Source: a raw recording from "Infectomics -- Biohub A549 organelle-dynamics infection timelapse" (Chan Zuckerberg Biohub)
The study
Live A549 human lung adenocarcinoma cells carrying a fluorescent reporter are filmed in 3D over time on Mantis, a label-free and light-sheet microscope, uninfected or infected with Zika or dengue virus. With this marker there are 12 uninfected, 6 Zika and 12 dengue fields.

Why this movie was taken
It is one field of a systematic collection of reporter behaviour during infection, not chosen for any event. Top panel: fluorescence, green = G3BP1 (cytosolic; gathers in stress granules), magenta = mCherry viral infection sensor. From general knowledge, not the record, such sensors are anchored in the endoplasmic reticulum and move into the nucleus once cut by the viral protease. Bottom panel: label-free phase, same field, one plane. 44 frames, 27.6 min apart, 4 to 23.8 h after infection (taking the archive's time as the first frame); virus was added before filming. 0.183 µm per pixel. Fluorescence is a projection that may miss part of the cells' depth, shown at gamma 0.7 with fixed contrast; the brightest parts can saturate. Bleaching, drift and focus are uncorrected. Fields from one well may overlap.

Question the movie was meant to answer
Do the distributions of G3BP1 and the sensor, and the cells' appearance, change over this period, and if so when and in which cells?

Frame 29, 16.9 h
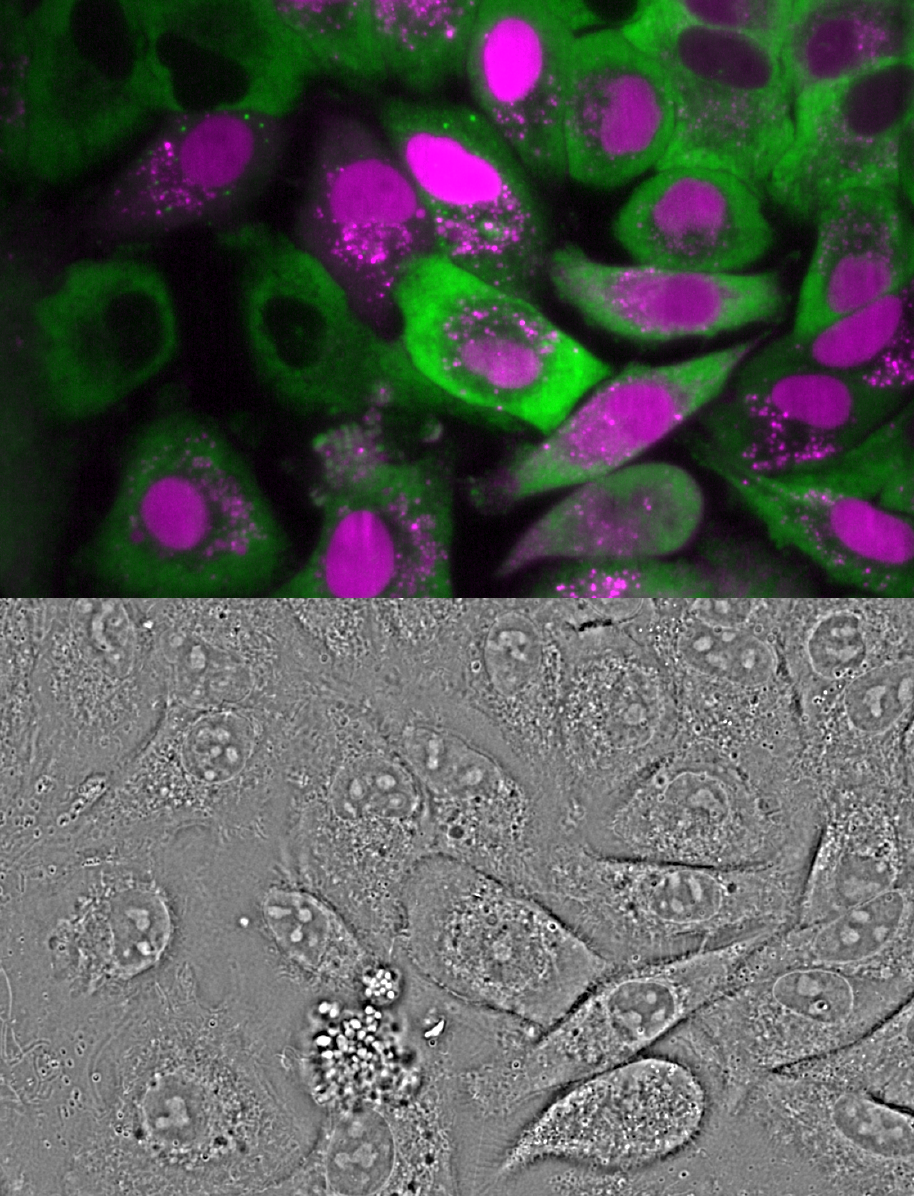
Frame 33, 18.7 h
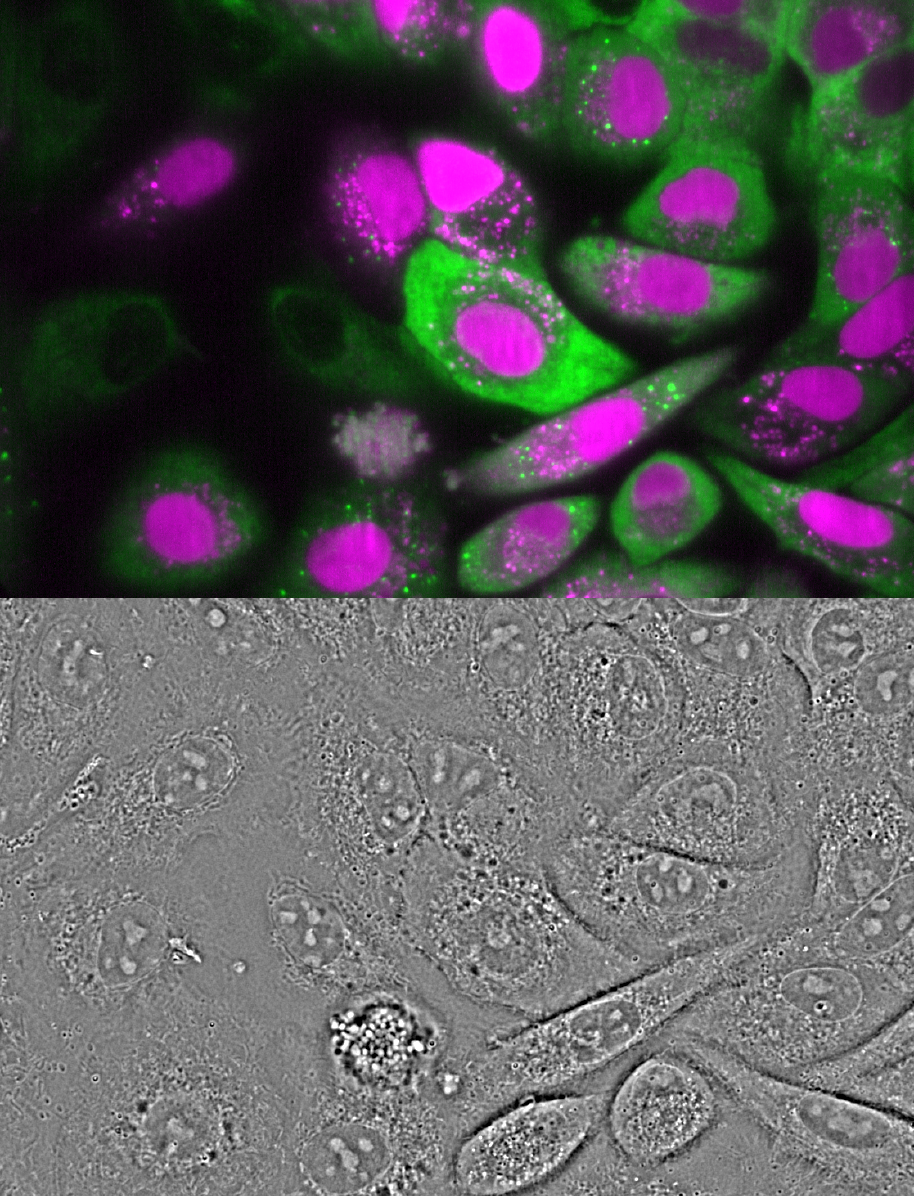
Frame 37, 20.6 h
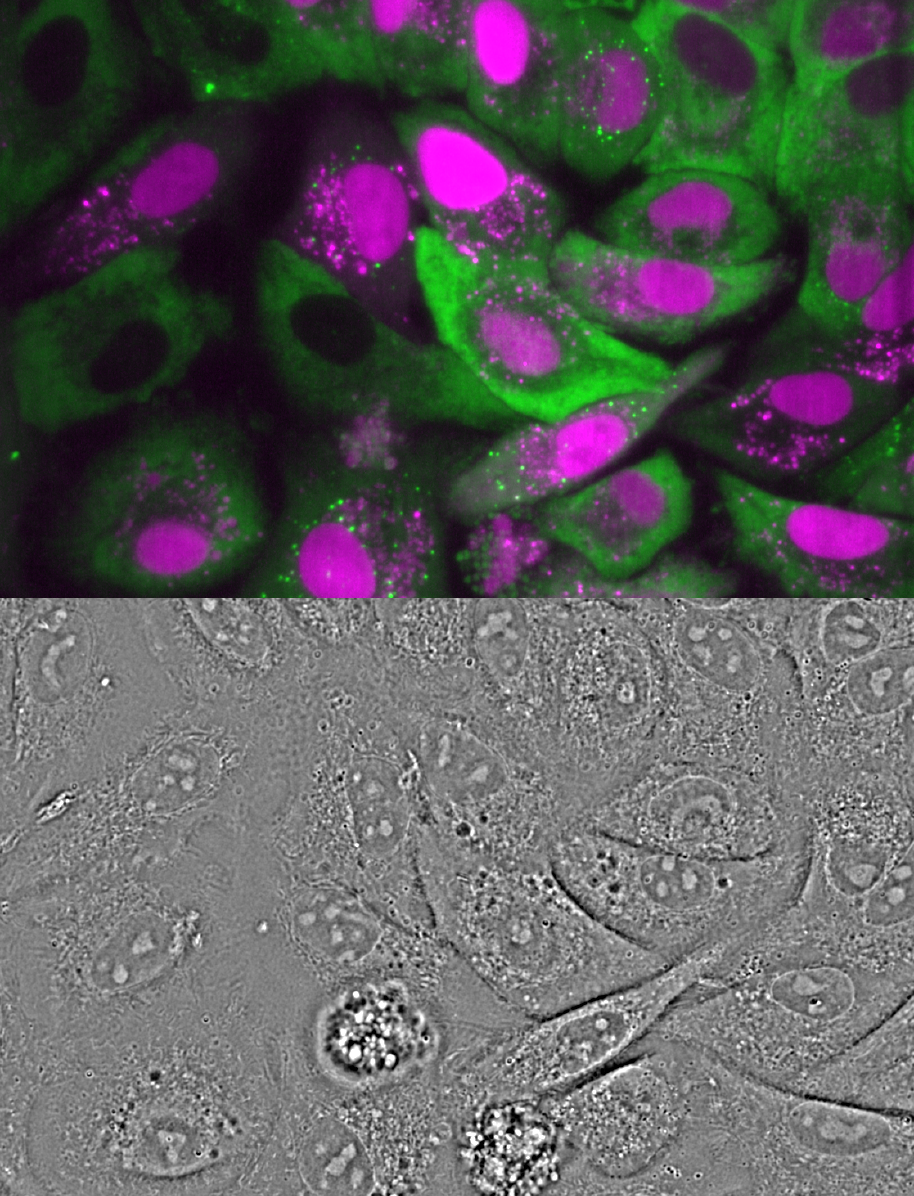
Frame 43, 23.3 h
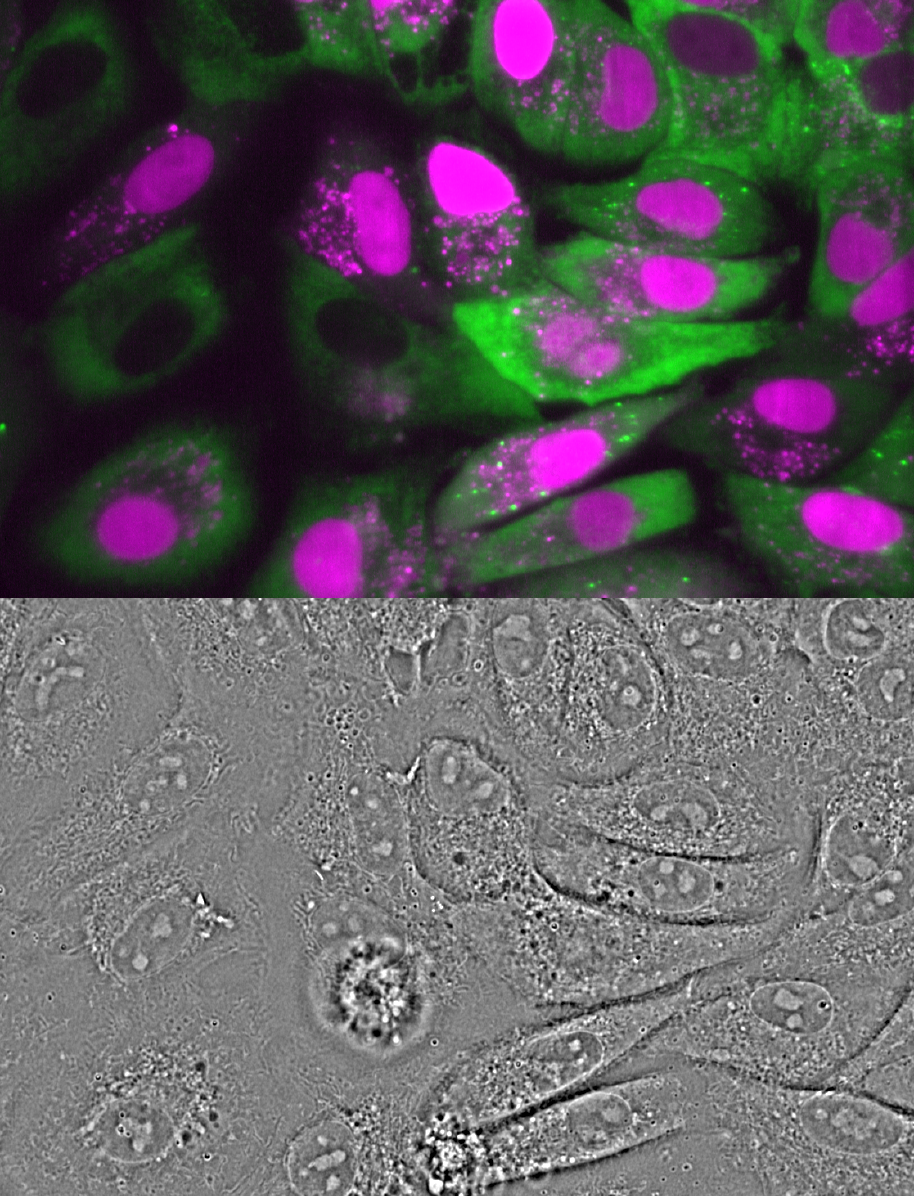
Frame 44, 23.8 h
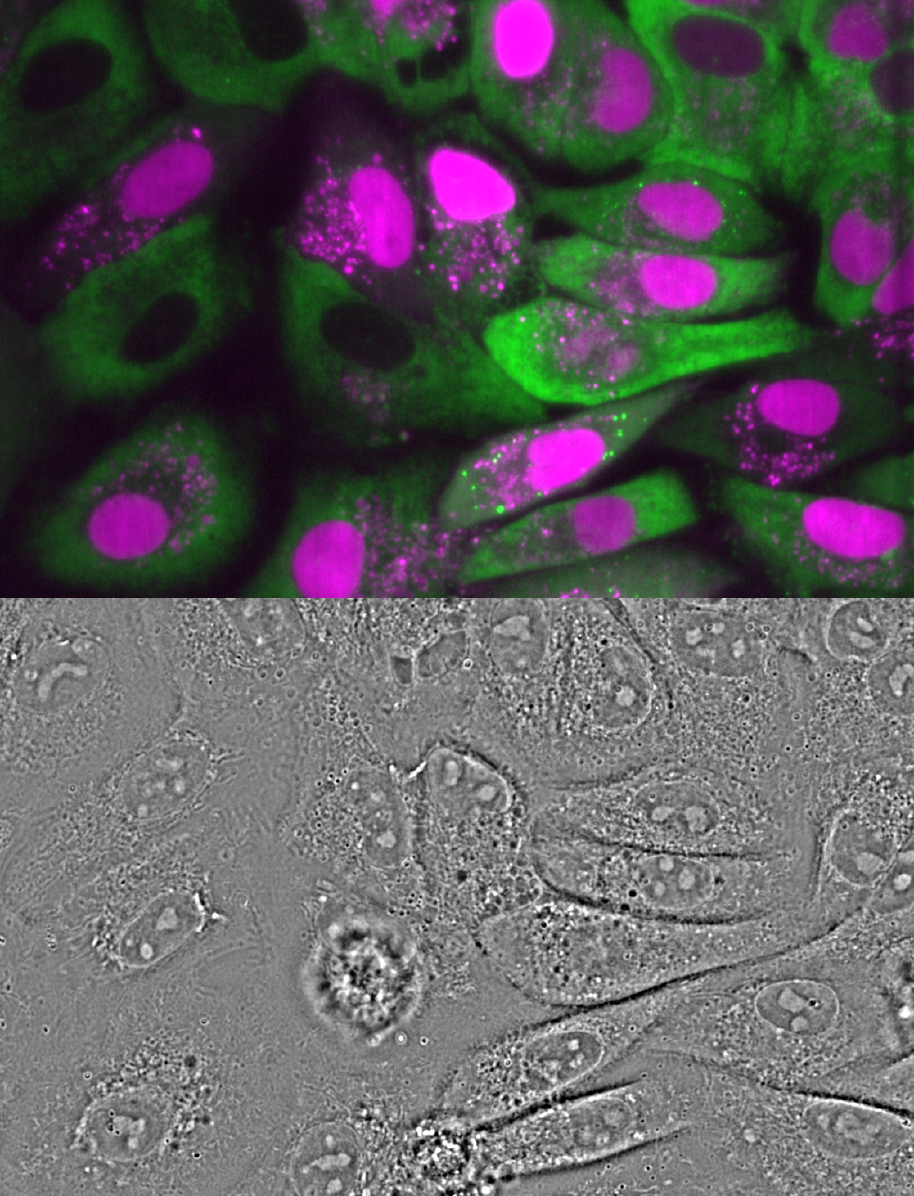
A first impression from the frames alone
One living cell fills with large clear vacuoles separated by thin strands. Seen: spaces excluding G3BP1 appear at 21.0-21.5 h, enlarge into a few large compartments by 23.3 h and persist at 23.8 h without collapse, unlike the two blebbing deaths. Known: massive ER-derived vacuolation is described for Zika and linked to paraptosis-like death. Inference: swollen ER here could be a similar outcome in a cell whose reporter suggests high protease activity; macropinosomes, swollen endosomes or another stress are alternatives. It is one cell, partly at the field edge.

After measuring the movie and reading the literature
Three dengue-exposed cells fill with watery compartments
About 21-22 hours after dengue virus was added, three cells in two of four sampled dengue fields (none in two uninfected fields) developed large watery compartments, and in one of the three these looked smaller again within two hours; the cause and the compartment are untested.

What is missing comes first. No movie here carries an ER or endosome marker or a fluid-phase dye, filming ends at 23.8 h, and automatic counting failed its positive control. Cause, compartment and fate are therefore untested.

What is seen is solid. In the top-edge cell, small spaces lacking G3BP1 appear at 21.0 h, many separated by strands at 21.5 h, and a few large ones remain at 22.9-23.8 h. Single-plane phase shows the same compartments with closed walls and smooth, dark, low-index content. The fluorescence is a projection with flickering focus, and the green minimum in the measured box was also low in two blurred frames before onset (0.030 and 0.041, against 0.019-0.022 later). The agreement of two independent channels, not that number, excludes a projection or display artefact.

The count is small: 1 clear and 1 incipient cell among about 24 nuclei here, and 2 clear cells in another field of the same well. That is 3 clear cells in 2 of 4 dengue fields and 1 of 2 dengue wells, against 0 of 2 uninfected fields sampled. By field this split has a chance probability of 0.4, so it does not show that infection is the cause. All affected cells have nuclear sensor, but so do most of their neighbours. I put a contribution of infection at about 70%, mainly on published precedent.

The reader suggested swollen ER and a paraptosis-like outcome. The sensor does not line the vacuoles, yet by then much of it is nuclear or punctate, so ER is neither shown nor excluded. No clear cell of the three collapsed, but follow-up was only one and a half to three hours. In one of three the vacuoles look smaller at frame 44 than at 40-42 (phase-dark area 113.8 to 71.0 um2). That measure also counts edges and reads as high in uninfected boxes, and a change of focus or shape could contribute. Reversal is a lead, not a result.

The record has no paper. The nearest work opened is Zika in myoblasts, with paraptosis-like vacuolation; a review describes ER-derived Zika vacuoles, and live dengue sensor imaging reports ER expansion without large vacuoles in the passages read. What may be new is the live, label-free timing in dengue-exposed A549 cells. I class it as a new case of a known kind, of modest interest. Counting such cells in all thirty fields and following them past 24 h would settle most of it.

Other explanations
1. Endosomes, lysosomes or macropinosomes: fits watery lumen and fusion; untested; about 40% as the compartment. 2. Stress not due to virus (light, evaporation, osmotic drift): fits similar onset in two fields of one well; 0 of 2 uninfected fields is weak evidence against; about 25% as the cause. 3. Gaps between cells or a thinned margin: rejected in the main cell and in C_4_000001, closed walls in phase inside the cell that change with time. 4. Focus, projection or display: rejected for the presence of vacuoles, because single-plane phase and projected fluorescence agree; not rejected for the apparent shrinkage. 5. Lipid droplets: unlikely; vacuoles are smooth, larger and merge, unlike the small ringed granules. 6. Blebbing death under way: not supported in the three cells.

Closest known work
Nearest opened: PMC7508361 (passages): Zika in primary human myoblasts, paraptosis-like vacuolation at 48 h, caspase-independent. Same: strong vacuolation in flavivirus-infected cells. Differs: Zika, myoblasts, electron microscopy with ER evidence. PMC6971992, opened (passages): review, Zika vacuoles are ER-derived and end in paraptosis-like death; it cites Monel et al. 2017 (PMC5470047, not opened), which used time-lapse. PMC9640912, opened (passages): live dengue ER-protease sensor in U2OS, nuclear signal from about 8 h, ER expansion; the passages returned for 'vacuol', 'vesicle' and 'dilat' show no large vacuoles. PMC8121593, not opened (abstract): dengue exposure vacuolates monocytic phagocytes. PMC11581322, not opened (abstract): transient vacuolation with BK polyomavirus, from 3 h. Left as possibly new: a live, label-free time course in dengue-exposed A549 cells and a single case of apparent shrinkage; the search was small.

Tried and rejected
First detector gave no output. Second failed its positive control: counts in vacuolated and control movies were alike. Green-hole counts also failed. Phase-dark area is unspecific: uninfected boxes read 32-107 um2 and one rose from 65.3 to 106.9 um2 between frames 34 and 40 without visible vacuoles; the ring cell read 57.7 um2 at frame 35, before its vacuoles; the lower-left box read 42-55 um2 before onset. Its rises and falls are supporting only where the images show the change. The cell with dark spots in C_2_002001, frames 40-44, is a blebbing corpse and was not counted. A few small dark spots were already visible in the ring cell at frame 36, so its onset at 22.4 h is that of clear vacuoles. No frequency per condition is claimed.

